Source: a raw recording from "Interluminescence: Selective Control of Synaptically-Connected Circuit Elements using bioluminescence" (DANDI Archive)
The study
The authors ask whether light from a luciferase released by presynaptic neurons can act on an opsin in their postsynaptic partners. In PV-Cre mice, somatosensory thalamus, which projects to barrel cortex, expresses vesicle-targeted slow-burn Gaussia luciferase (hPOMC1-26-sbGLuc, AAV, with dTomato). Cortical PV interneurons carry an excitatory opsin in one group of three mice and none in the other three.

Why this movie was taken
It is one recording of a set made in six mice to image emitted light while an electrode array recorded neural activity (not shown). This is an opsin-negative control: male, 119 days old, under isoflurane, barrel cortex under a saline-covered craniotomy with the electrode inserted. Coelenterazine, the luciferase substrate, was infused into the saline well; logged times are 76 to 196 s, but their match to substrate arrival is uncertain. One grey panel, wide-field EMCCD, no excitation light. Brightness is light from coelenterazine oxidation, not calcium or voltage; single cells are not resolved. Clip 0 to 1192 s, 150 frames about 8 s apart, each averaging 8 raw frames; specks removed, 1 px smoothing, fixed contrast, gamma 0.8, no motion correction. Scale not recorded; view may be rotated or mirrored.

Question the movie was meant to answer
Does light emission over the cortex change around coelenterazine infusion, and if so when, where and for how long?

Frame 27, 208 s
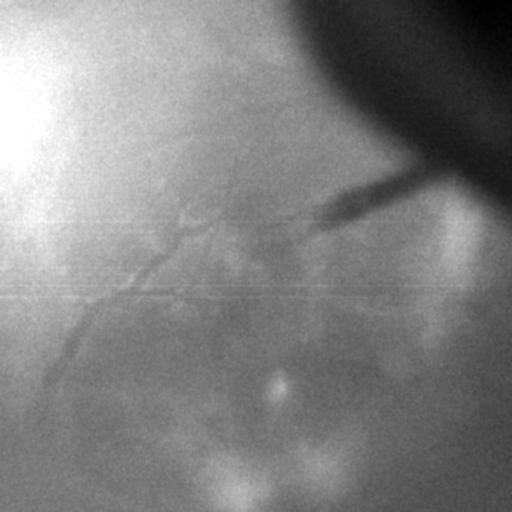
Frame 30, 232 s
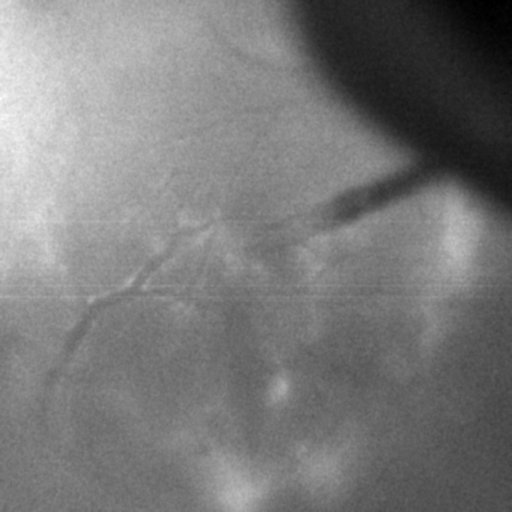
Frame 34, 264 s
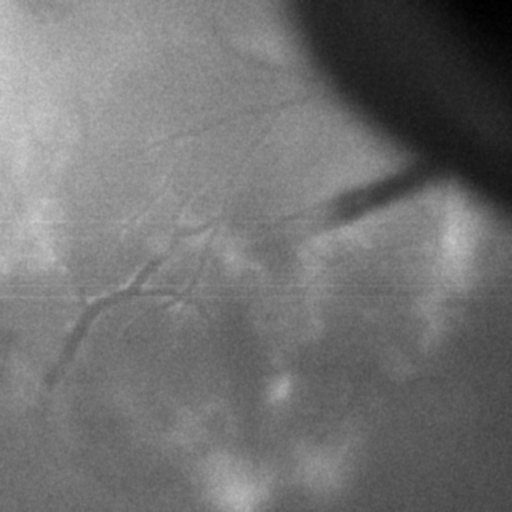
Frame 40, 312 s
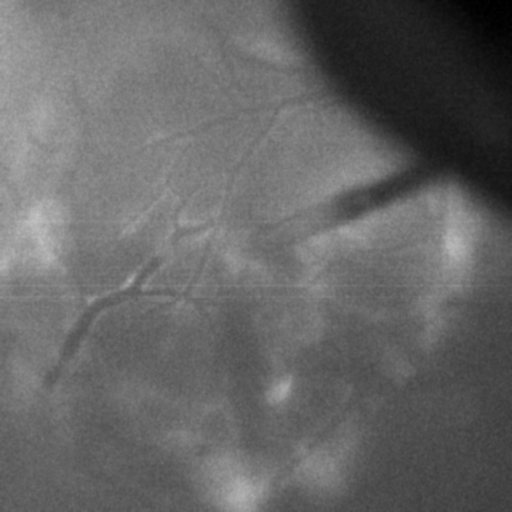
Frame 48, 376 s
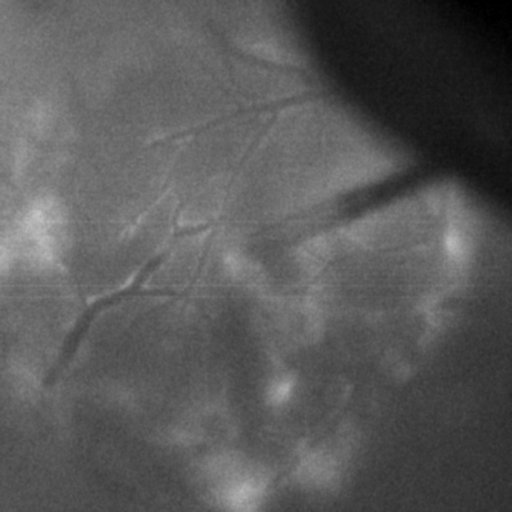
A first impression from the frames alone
A single tissue-fixed emitter brightens and rounds out for about 15 min while the fluid glow decays. Frames: the spot is small and tilted-oval at 208 to 312 s, then a larger, rounder spot with a soft halo by about 544 to 624 s, and it persists to 1192 s. The notes put its gain at about a third from 376 to 1192 s, while surrounding haze falls. Knowledge: light scattered from a fading well should fade with the well, and constant stray light should not grow. Inference: a local reaction with its own slow kinetics, such as coelenterazine reaching enzyme-rich or damaged tissue, with the broadening reflecting a deeper or spreading source. It could be sbGLuc released or leaked from a dense group of thalamic terminals, or superoxide-driven oxidation at an injury. Changing focus through the saline could also broaden the spot, but would not easily raise its total light.

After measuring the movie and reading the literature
Tissue-fixed glow spots strengthen as fluid glow fades
After a light-making chemical was washed over a mouse's exposed brain, a spot about 0.2 mm wide that stays with the tissue brightened and widened for about 15 minutes while the general glow faded, but it was one of three such spots out of 21 bright sites, and we cannot tell whether it made more light or was simply seen better as the fluid above it cleared.

What decides the cause is missing: there is no vehicle or luciferase-free mouse, reflected-light image, dTomato image or histology. The one test of fluid clearing that I could run went against the idea that the spot has its own time course.

What is seen is sound. After coelenterazine entered the well, a compact spot emerged through the fluid glow. From 376 to 1192 s its raw core rose 1.34-fold while mid-tissue light more than halved. Background-subtracted light rose 1.9-fold inside 12 px and 2.8-fold inside 40 px. It widened, its halo gaining more than its core, and from about 300 s it moved with nearby vessels. It is not single: 3 of 21 bright sites in this movie brightened outright by more than 10%, while 20 of 21 gained local contrast.

In the other four movies 44 of 46 bright sites gained local contrast, but only 4 of 46 brightened outright, three of them in a mouse whose substrate arrived late. Strong brightening is therefore uncommon, while contrast gain is nearly universal.

The universal part matters. Across this movie, absolute contrast of fine vessels rose 1.75- to 2.93-fold in every distance band up to 320 px, matching the spot core's 1.79-fold, and spot growth mirrored haze loss (r -0.99 early). Two readings fit. Either substrate soaks in and emission moves from fluid into tissue, strongest where enzyme or permeability is high (about 40%), or cloudy fluid clears over a nearly constant source (about 35%). Widening favours the first, because loss of scatter should sharpen a spot; the field-wide vessel change fits both. Luciferase-independent oxidation at damaged tissue stays possible: coelenterazine reports superoxide in cells within 15 min, but luciferase-free mice given h-CTZ intravenously showed only camera-level light. Injury alone fails to predict the behaviour, since the electrode-entry site here dims. Release from thalamic terminals is untested.

Averaging, smoothing and display cannot make an 800 s trend in one patch; the excerpt merely hides how it ends.

The source paper reduces each mouse to one circle by the electrode and no passage I read mentions spots. The nearest opened work, on choroid plexus, already shows slow, route-dependent light spreading with substrate. What remains is a caution: under a topical well, light is patchy and neighbouring places can change in opposite directions, so one region does not describe the field.

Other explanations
(a) Unveiling: glowing or cloudy fluid over a roughly constant source clears, or focus through it improves. About 35%. For: spot growth mirrors haze (r -0.99 at 384-600 s); field-wide vessel contrast rises 1.75-2.93-fold, as much as the spot core (1.79-fold), with similar timing; 44 of 46 sites elsewhere gain contrast. Against: loss of scatter should sharpen a spot and raise the core more than the halo; the reverse was measured. Additive haze alone cannot raise raw brightness, so real loss of attenuation would be needed.
(b) Luciferase-independent oxidation at damaged tissue (superoxide, plasma protein). About 12%. For: native coelenterazine light from cells reaches its maximum within 15 min and holds (PMC4709142). Against: luciferase-free mice given h-CTZ intravenously showed only camera-level light (PMC12175009), though by another route. The albumin passages read concern modified analogues.
(c) Release or leak of sbGLuc from thalamic terminals accumulating at the spot: about 6%. No stimulus, activity or expression map.
(d) Focus or refraction alone: about 5%; could shape the early tilted oval, cannot by itself raise light in a wide window.
(e) Camera gain, saturation, averaging: about 2%.

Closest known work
Nearest opened: PMC11213259 (passages), choroid plexus bioluminescence. Same: slow, route-dependent rise and light spreading along the path of substrate diffusion. Differs: tissue, tethered luciferase (LMO3), no fixed cortical spot under a topical well. What is left as new is only the description of patchy, tissue-fixed emitters under a topical well.
PMC8752598 (source, passages opened): same experiment; one ROI, no spatial analysis.
PMC12175009 (passages): LMO7 through thinned skull, intravenous h-CTZ, luciferase-free control at camera-noise level. No topical well, no spots in the passages read.
PMC4709142 (passages): coelenterazine as superoxide reporter without luciferase; no cortex.
PMC11945097 (passages): review; albumin acts as pseudo-luciferase on certain analogues.
PMC4927601 (search opening only): coelenterazine for gut inflammation.

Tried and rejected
Rejected: saturation (core 1808 of about 2414); global gain change (other tissue falls); capture artefact of a small aperture (wider windows rise more); tissue drift (1-2 px, followed by the spot).
Not upheld: uniqueness (3 of 21 sites); an injury rule (electrode-entry site dims); a private time course (field-wide vessel contrast rises equally).
Raw-data processing: 8-frame averaging, 1 px smoothing, speck removal, fixed contrast and gamma cannot create an 800 s trend in a spot tens of px wide; 8-bit rounding is small against it. The excerpt stops at 1192 s, so the end of the rise is unseen; absolute values depend on inverting the stated gamma.
My first coordinates for electrode entry and rim were wrong and corrected in a check. A left-vessel measure had shown only 1.18-fold contrast gain from 376 s (unmatched high-pass RMS including noise); the template projection in a check, less affected by noise, replaces it and favours the veil rival. Before 128 s the spot is mixed with a moving fluid boundary. Searches 21-23, 25-27, 30-32 found no matching report; they cover titles and abstracts only.

